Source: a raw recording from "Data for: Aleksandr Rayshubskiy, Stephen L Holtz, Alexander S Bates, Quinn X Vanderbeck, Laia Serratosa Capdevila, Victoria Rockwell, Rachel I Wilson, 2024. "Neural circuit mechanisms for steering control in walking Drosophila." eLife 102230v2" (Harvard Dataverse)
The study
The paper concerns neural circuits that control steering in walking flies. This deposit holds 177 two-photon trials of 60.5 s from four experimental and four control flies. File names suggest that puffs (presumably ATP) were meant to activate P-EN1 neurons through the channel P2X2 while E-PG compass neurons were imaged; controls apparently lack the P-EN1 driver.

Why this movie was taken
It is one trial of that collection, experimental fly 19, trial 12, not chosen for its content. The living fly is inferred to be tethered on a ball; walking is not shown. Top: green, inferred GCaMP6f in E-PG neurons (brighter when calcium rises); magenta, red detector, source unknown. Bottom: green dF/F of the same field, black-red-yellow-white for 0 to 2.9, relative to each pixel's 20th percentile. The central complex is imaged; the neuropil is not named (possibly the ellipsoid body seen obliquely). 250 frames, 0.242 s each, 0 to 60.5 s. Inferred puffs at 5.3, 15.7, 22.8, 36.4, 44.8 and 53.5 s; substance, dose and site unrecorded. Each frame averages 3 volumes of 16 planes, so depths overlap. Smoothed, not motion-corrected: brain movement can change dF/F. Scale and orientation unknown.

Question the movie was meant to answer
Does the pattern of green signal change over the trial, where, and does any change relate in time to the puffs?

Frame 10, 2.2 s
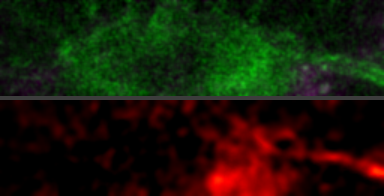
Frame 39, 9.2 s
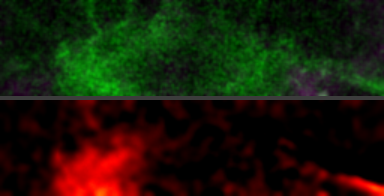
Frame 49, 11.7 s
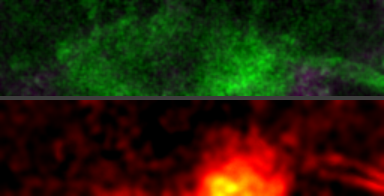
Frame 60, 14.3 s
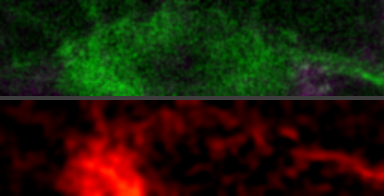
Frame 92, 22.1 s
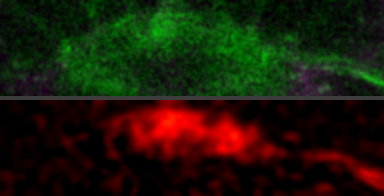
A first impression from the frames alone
The bright path within the neurite bundle seems to change with the position of the E-PG bump. In the sampled frames the bundle is a raised, arched strand when the bump is in the neurite-side flank (11.9, 25.8, 31.1, 32.8, 37.9, 41.8, 43.0, 56.1 s). It forks when the lower ring is strongly active (23.3, 24.1, 46.4, 54.4, 55.2 s). It is mostly a low, short streak when the bump is opposite (9.2, 10.2, 19.0, 36.2, 44.7, 48.4 s) or often on the crown (27.2, 35.0, 56.9, 59.5 s). Earlier notes judged that bundle brightness does not track the bump, but its geometry may. Inference: neurites from different wedges could run at different places or depths, giving the bundle a topographic order. The main rival is brain displacement that itself correlates with bump position, which would be informative because it would link posture or turning to the compass and warn of a bias in dF/F. Exceptions such as 13.6 and 20.7 s show that the match is imperfect.

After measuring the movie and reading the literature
Fibre strands beside fly compass differ in activity
In one recording of one fly, brain motion explains most of the bundle's bending beside the compass ring, but an upper strand lit up in 8 of 8 visits of compass activity to the near side of the ring while a lower strand did not.

What could not be tested comes first. Fly 19's only other offered trial has no brain image, so the main result is one trial of one fly. Cell identity, strand depth and wiring order are untested.

E-PG neurons carry the fly's heading as a bump of activity on the ellipsoid body and also send processes sideways, probably towards the gall. The first reader saw a bundle beside the ring look raised, forked or low with bump position, and named brain movement as the main rival. Each idea explains part of it.

The path is mostly movement. The field slides by up to about 15 pixels vertically, and this explains 92% of bundle height. Both admitted exceptions and several 'low' frames are displaced, though four other low frames are not. Displacement is not significantly related to bump position (R2 0.02), so this trial gives no support for a link between posture and compass.

The strands' relative brightness is not movement. After alignment, the upper strand exceeds the lower in 8 of 8 bump visits to the neurite-side flank, 4 of them away from puffs, and in 0 of 10 visits to the opposite side; at the crown the lower strand is brighter in 4 of 5. A branch is raised in 7 of 7 lower-ring visits. Phase predicts held-out blocks with R2 0.48, motion 0.02, and three registrations agree. Tuning survives in low-motion frames and away from puffs.

The lower strand is the weak part. Its crown tuning is absent near the ring (R2 0.00 at x340) and appears further out (0.30 at x368). It may simply lack flank signal.

Other flies help little. In fly 17 only the upper part responds, in 4 of 4 right-side events, 3 of them just after puffs. Control fly 04 has upper>lower in 2 of 5 and 3 of 3 lower-right events in two trials, with both parts rising. In fly 23 it is 4 of 6, with one unresolved strand. A lower strand preferring the crown was seen in 0 of 4 other movies, where bumps rarely went there.

Averaging 16 planes can merge strands and hide depth motion. It would not by itself make contrast follow the bump, and a crude depth proxy was unrelated to phase.

The best reading is that E-PG neurites from different ring sectors are partly separate in this fly's lateral bundle. The nearest paper opened, PMC9477501, sorts alternate wedges into dorsal and ventral gall. Strand-by-strand activity is what would be new; I did not find it in the passages read or in ten searches. It may prove ordinary anatomy: neurites joining the bundle where they leave the ring.

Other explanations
1) Displacement alone: explains the path, not the contrast (cross-validated R2 0.02 against 0.48 for phase). 0.06 as the whole account.
2) Depth motion tied to the bump: no single-plane test possible; red brightness is unrelated to phase and lateral shift is not significantly related. 0.07.
3) Light spread from the ring: tested by flanking rows. Background is weakly tuned (amplitude 0.005 against 0.083 for the upper strand at x354), but at x368 the row above is tuned to -61 deg, probably the branch. The ring's lower part is cropped, so distances are uncertain. 0.08.
4) Puff artefact: 4 flank visits outside puff windows all agree, and tuning persists away from puffs; but the strongest branch events follow puffs, as does lower-ring activity. 0.05.
5) Odd/even dorsal/ventral gall sorting: tiles at 90-degree steps would give similar strand responses under a broad bump; few cells or uneven driver expression could still produce the contrast. 0.2.
6) One strand holds another cell type, or soma or bridge neurites, in the LexA line: not testable. 0.15.

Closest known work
Nearest: PMC9477501 (opened, passages). E-PGs from odd and even wedges target dorsal or ventral gall, each compartment holding four tiles 90 degrees apart. Same neurons and likely target; differs: EM anatomy at the gall, alternating rather than sector-wise, no activity. Left as new: unequal bump-dependent activity of strands in the bundle.
PMC6283239 (opened, passages): odd/even glomerulus-to-gall rule for tile and canal cells; anatomy only.
PMC5440168 (opened, passages): E-PG bump imaging and E-PG imaging in gall; says gall arborizations show no stereotyped pattern; no strand tuning in the passages seen.
PMC6386519 (opened, passages): Toy needed for E-PG projection to gall; no tract order in the passages seen.
PMC12279373 (opened, passages): source; bump in EB only.

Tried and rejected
Bump position predicts displacement: not supported. Bundle bending as a signal: mostly displacement. Puff-only effect: rejected. Stereotyped order across flies: not established. Crown preference of the lower strand all along its length: not supported (R2 0.00 at x340). First tracking hit its 8 px limit, redone at 12 px. Circular-shift p values use 211 correlated shifts and are rough; regions were drawn on the same data, so visit counts are not blind. Raw data: 16 planes and 3 volumes are averaged, which can merge strands at different depths, blur within-frame motion and hide depth movement. Averaging alone would not create phase-dependent contrast unless depth motion followed the bump.

